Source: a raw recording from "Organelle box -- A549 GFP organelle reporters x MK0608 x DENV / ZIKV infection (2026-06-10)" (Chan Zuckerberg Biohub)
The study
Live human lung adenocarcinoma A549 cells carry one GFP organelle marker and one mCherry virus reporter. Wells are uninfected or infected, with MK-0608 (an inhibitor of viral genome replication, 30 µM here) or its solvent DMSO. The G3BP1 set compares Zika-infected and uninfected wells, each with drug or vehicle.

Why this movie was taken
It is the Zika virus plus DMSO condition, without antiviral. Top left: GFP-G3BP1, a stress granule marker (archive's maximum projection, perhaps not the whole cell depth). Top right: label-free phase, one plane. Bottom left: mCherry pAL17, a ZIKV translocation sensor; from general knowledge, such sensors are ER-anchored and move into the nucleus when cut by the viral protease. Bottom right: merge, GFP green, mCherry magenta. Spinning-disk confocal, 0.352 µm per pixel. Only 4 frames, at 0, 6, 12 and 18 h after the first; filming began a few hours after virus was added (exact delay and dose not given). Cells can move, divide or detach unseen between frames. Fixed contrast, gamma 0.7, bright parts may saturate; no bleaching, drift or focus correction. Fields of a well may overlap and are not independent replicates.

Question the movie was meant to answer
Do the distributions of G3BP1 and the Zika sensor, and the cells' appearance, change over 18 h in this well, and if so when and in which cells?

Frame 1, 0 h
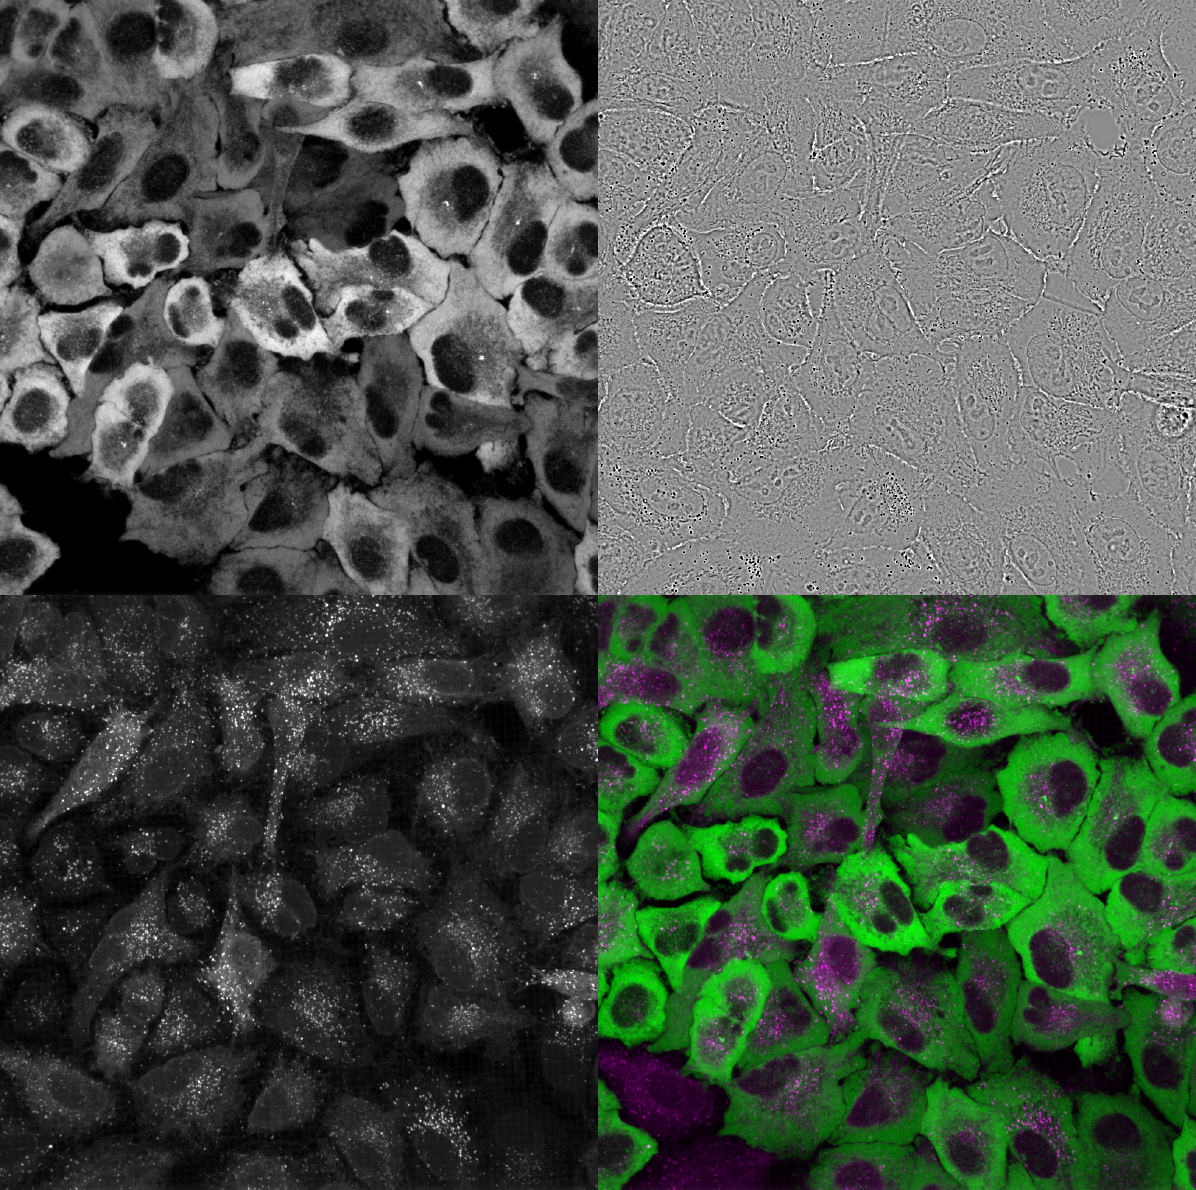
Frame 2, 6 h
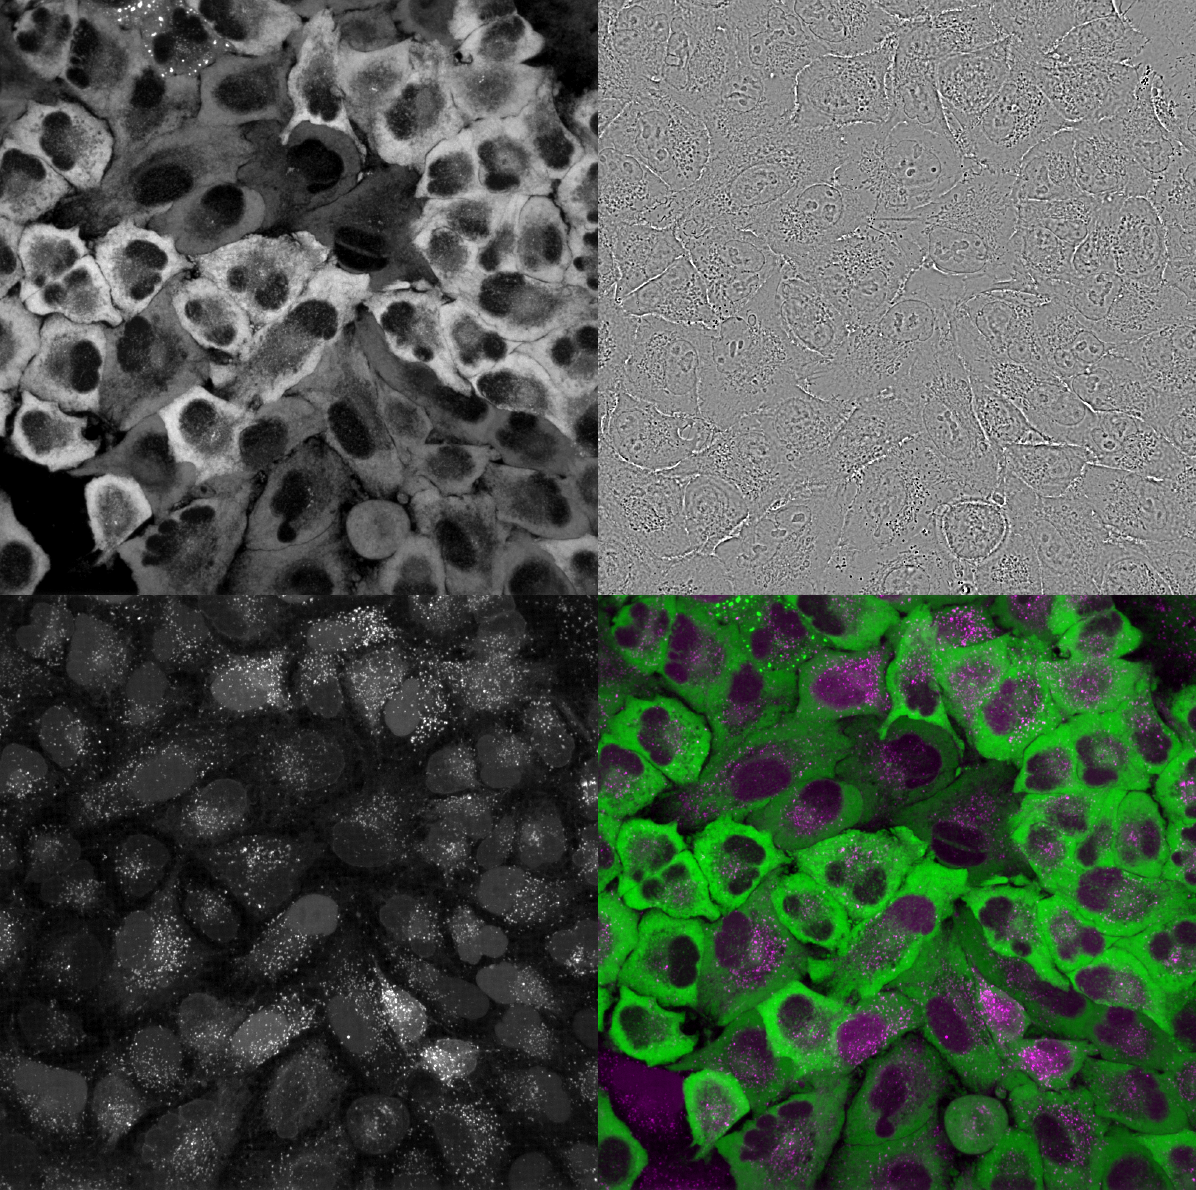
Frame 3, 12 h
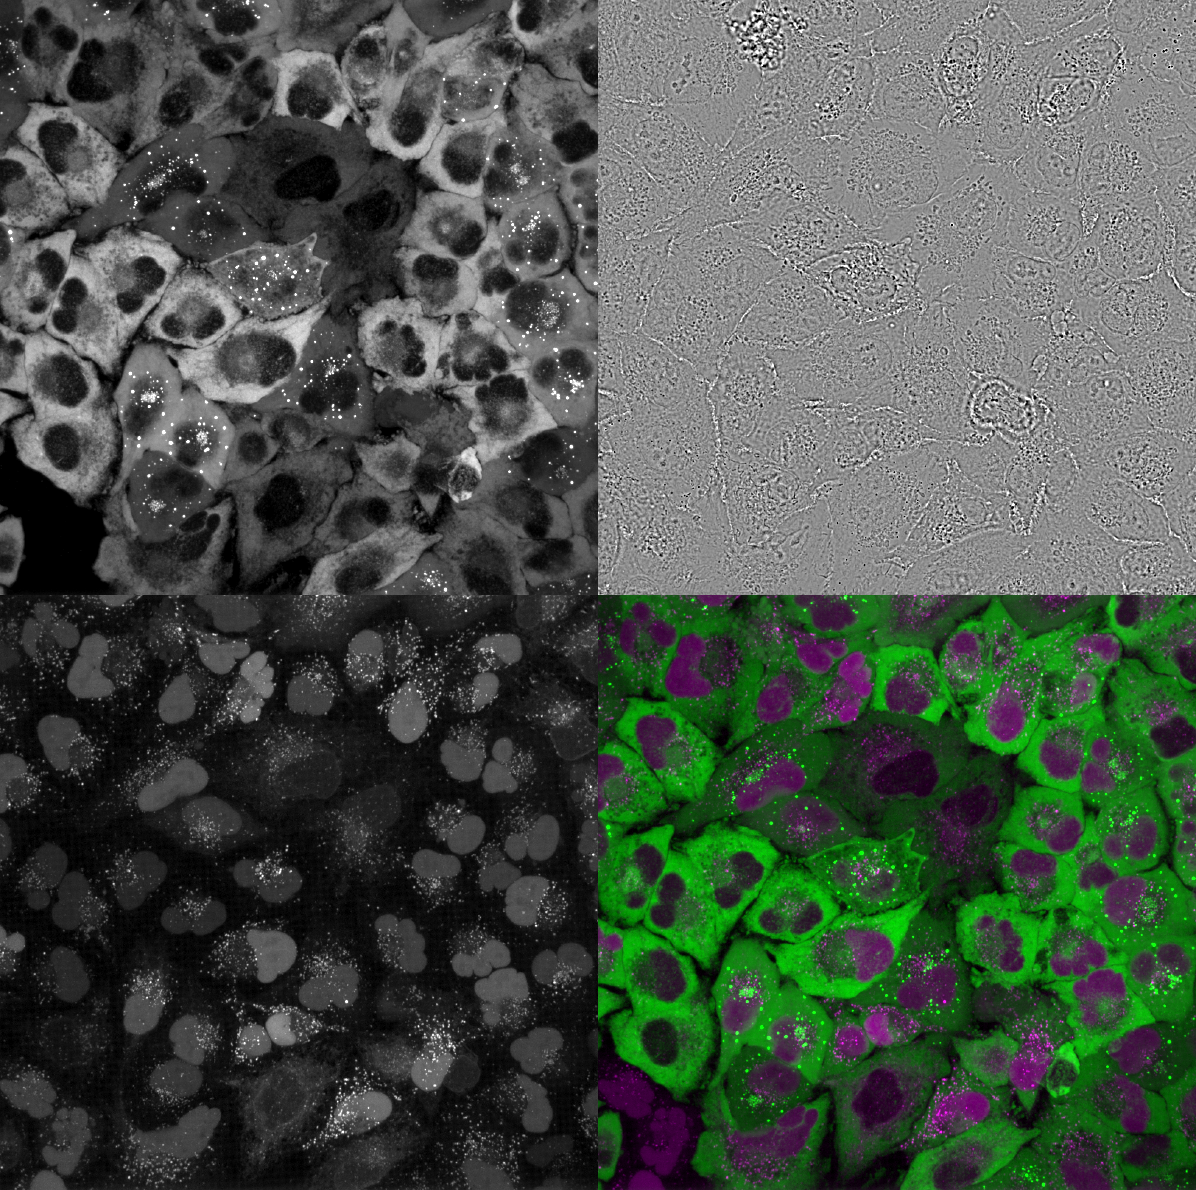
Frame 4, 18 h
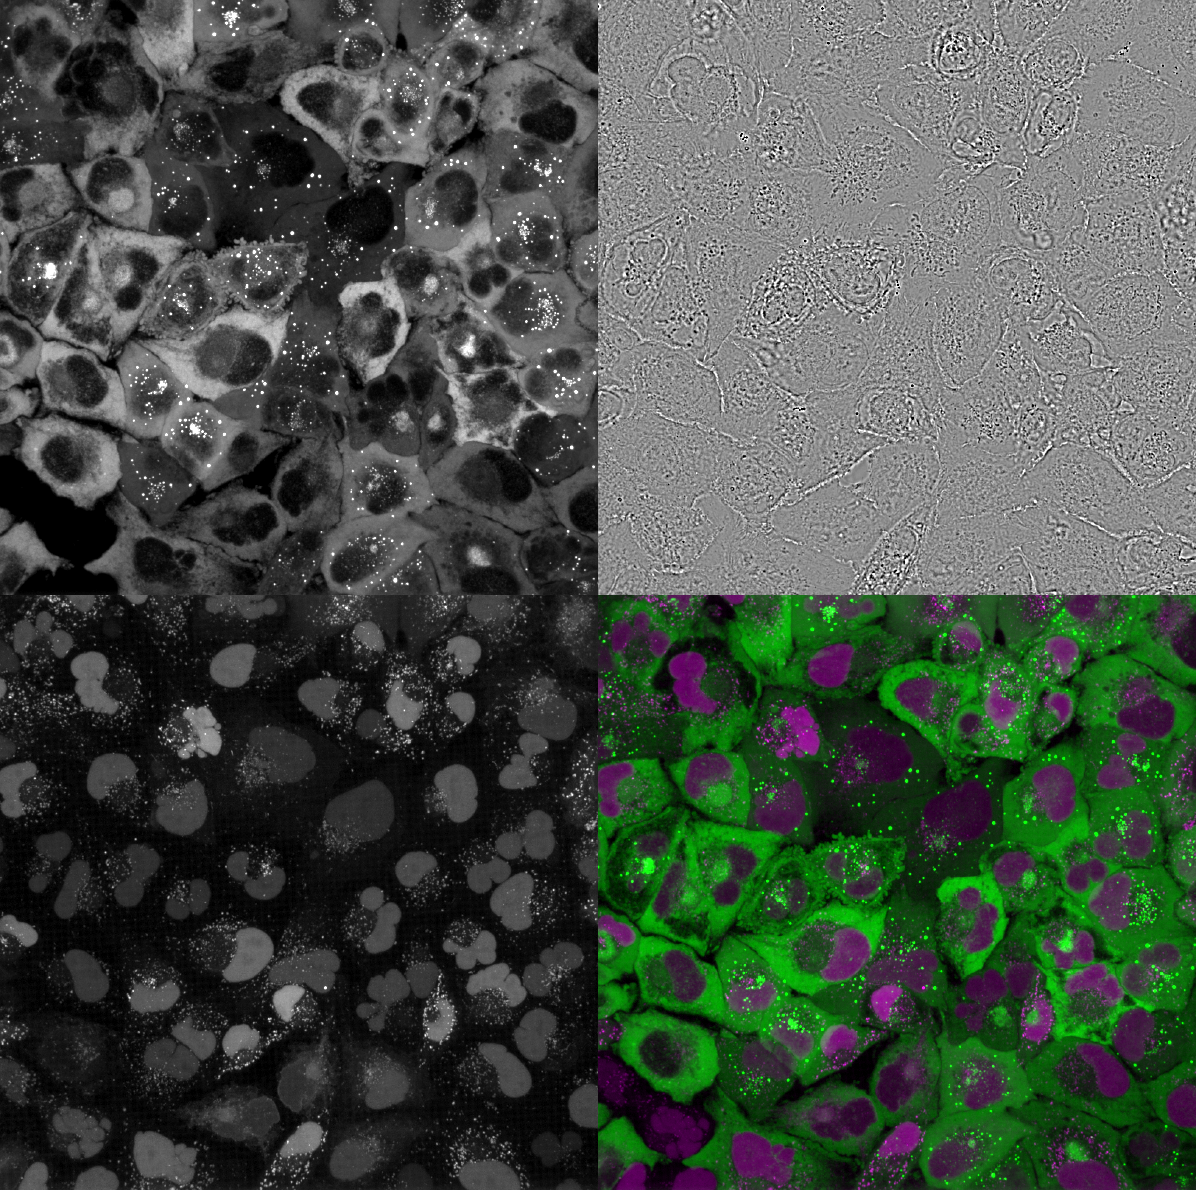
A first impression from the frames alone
Granules form mostly in cells with dim diffuse G3BP1, while the brightest cells stay diffuse. At 12 h most granule-bearing cells have dim or intermediate cytoplasm, whereas the brightest cells mostly keep G3BP1 diffuse or hold only a juxtanuclear body. From established knowledge, more G3BP1 should favour condensation, so the opposite ordering is unexpected. Excess G3BP1 might be held soluble by a viral protein, GFP level might track infection timing or clonal state, or condensation and translational arrest might have dimmed the cells. The two large cells that were already G3BP1-poor before forming granules argue against dimming as the only cause.

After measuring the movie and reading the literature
Many cells dim while G3BP1 granules appear
In two fields of one Zika-infected well, 25 of 28 hand-tracked cells that gained G3BP1 granules lost more than a fifth of their cytoplasmic G3BP1 signal over the same 6 hours, against 12 of 45 intervals without granules, but whether cells that start dim are more prone to form granules is not settled.

Tests the claim needs but lacks come first: blinded outlines, whole-cell integrated GFP, control for sensor stage and cell thickness, and a second infected well. None was done; the last cannot be done here. The one decisive test that could be run, whether GFP before granules predicts them, did not reach significance.

The first reader saw that granules sit mostly in dim cells while the brightest stay diffuse. In the main field at 12 h, 0 of 17 granule cells but 14 of 33 others have cytoplasm above 0.386 (medians 0.263 vs 0.305, p=0.02). The overlap is wide; two other fields go the same way without significance (p=0.07, 0.24) and poor automatic outlines show no difference. Granules transplanted into bright cytoplasm are recovered 78-100% of the time, so poor detection explains little. Granules were absent from the uninfected field and in one object of 65 at 18 h with MK-0608.

Following cells by hand, 25 of 28 that gained granules fell below 0.8 of their earlier cytoplasmic GFP, against 12 of 45 intervals in cells without them (median ratios 0.61 vs 0.86, p=0.07; 0.60 vs 0.92, p=0.001; f14 0.58 vs 0.83, p=0.002). Against this: with the first, coarser points the same comparisons gave p=0.16 and 0.17; two converting cells brightened; f14 cell A at 12-18 h dimmed no more than its neighbours. So dimming with granule formation is probable in this well, its size uncertain. Because the GFP is a maximum projection, flattening or spreading could produce part or all of the fall; field-wide bleaching could not.

Whether low GFP predisposes is open: AUC 0.34 and 0.25 in the main field (p=0.17, 0.056), 0.46 in f14, 0.39 for both at 6-12 h (p=0.18). Median nuclear sensor is equal (0.139), yet 11 of 27 non-granule cells fall below every granule cell, so infection stage contributes; 9 of 12 bright diffuse cells are nevertheless in the granule range.

Mechanism is untested. PKR signalling in Zika-infected A549 cells fits the timing, although that study found no translation arrest; RNase L bodies look similar. The nearest paper opened, PMC6613768, reports granules in about 10% of infected Huh7 cells and a modest fall in bulk G3BP1. What is left as new is the pairing of loss and granules in the same live cells: two fields of one well.

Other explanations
1) Cells that start dim are more prone, or high G3BP1 protects. For: main AUC 0.34 and 0.25 (p=0.17, 0.056). Against: f14 AUC 0.46, both fields p=0.18; bright cells convert. 0.3 as a real contributor. 2) Infection timing or clonal GFP level. For: 11/27 non-granule cells have sensor below every granule cell, so stage matters for some. Against as full account: 9/12 bright diffuse cells have nuclear sensor at or above 0.133, within the granule range. 0.35 contributor. 3) Projection and shape: granule cells look smooth and may flatten or spread; a maximum projection reports local brightness, not amount per cell, and could produce part or all of the dimming. Not tested; 0.35 contributor. 4) Hand placement of points: significance changed between; not excluded as inflating the size, 0.2 as main cause. 5) Missed granules in bright cells: transplant test argues against, 0.05. 6) Viral protein keeping G3BP1 soluble: not testable here, 0.15.

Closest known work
Nearest opened: PMC6613768 (passages): ZIKV in Huh7, about 10% of infected cells with TIA-1 granules and a modest fall in total G3BP1 by Western blot. Same: granules in a minority, lower G3BP1. Different: fixed cells, bulk protein, no per-cell link between the two. PMC7008361 (passages): RNase L gives G3BP1 bodies smaller and rounder than stress granules after dsRNA lipofection in human cells; the puncta here look similar (median about 1.05 um) but identity is untested. PMC8177694 (passages): RNase L blocks mRNA export heterogeneously between cells; cites ZIKV activating RNase L. PMC10653888 (passages): ZIKV in A549 gives PKR-dependent p-eIF2alpha after 12 h, peaking at 24 h, but NO translation arrest with ZIKV, which counts against simple shutdown. PMC5531678 (abstract opening only): ZIKV inhibits granule assembly. Left as new: the same-cell pairing of cytoplasmic GFP-G3BP1 loss with granule appearance in live Zika-infected cells, not seen in what I read.

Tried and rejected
Automatic watershed: no cytoplasm difference (main 12 h 0.217 granule vs 0.174, p=0.13), outlines locked onto nuclei; its null is reported but not relied on. Spot density by background: threshold 0.12 counted texture in uninfected bright cytoplasm. First manual points fell on edges; same direction, weaker; corrected in a check, after seeing it. f12 point list crashed. Not run: blinded re-placement, outlines with whole-cell integrated GFP, sensor-controlled prediction, area or thickness control, tracking in f12 and f13. Cannot be run here: replicate infected well, sub-hourly imaging, total or untagged G3BP1, arsenite, PKR or RNase L loss.

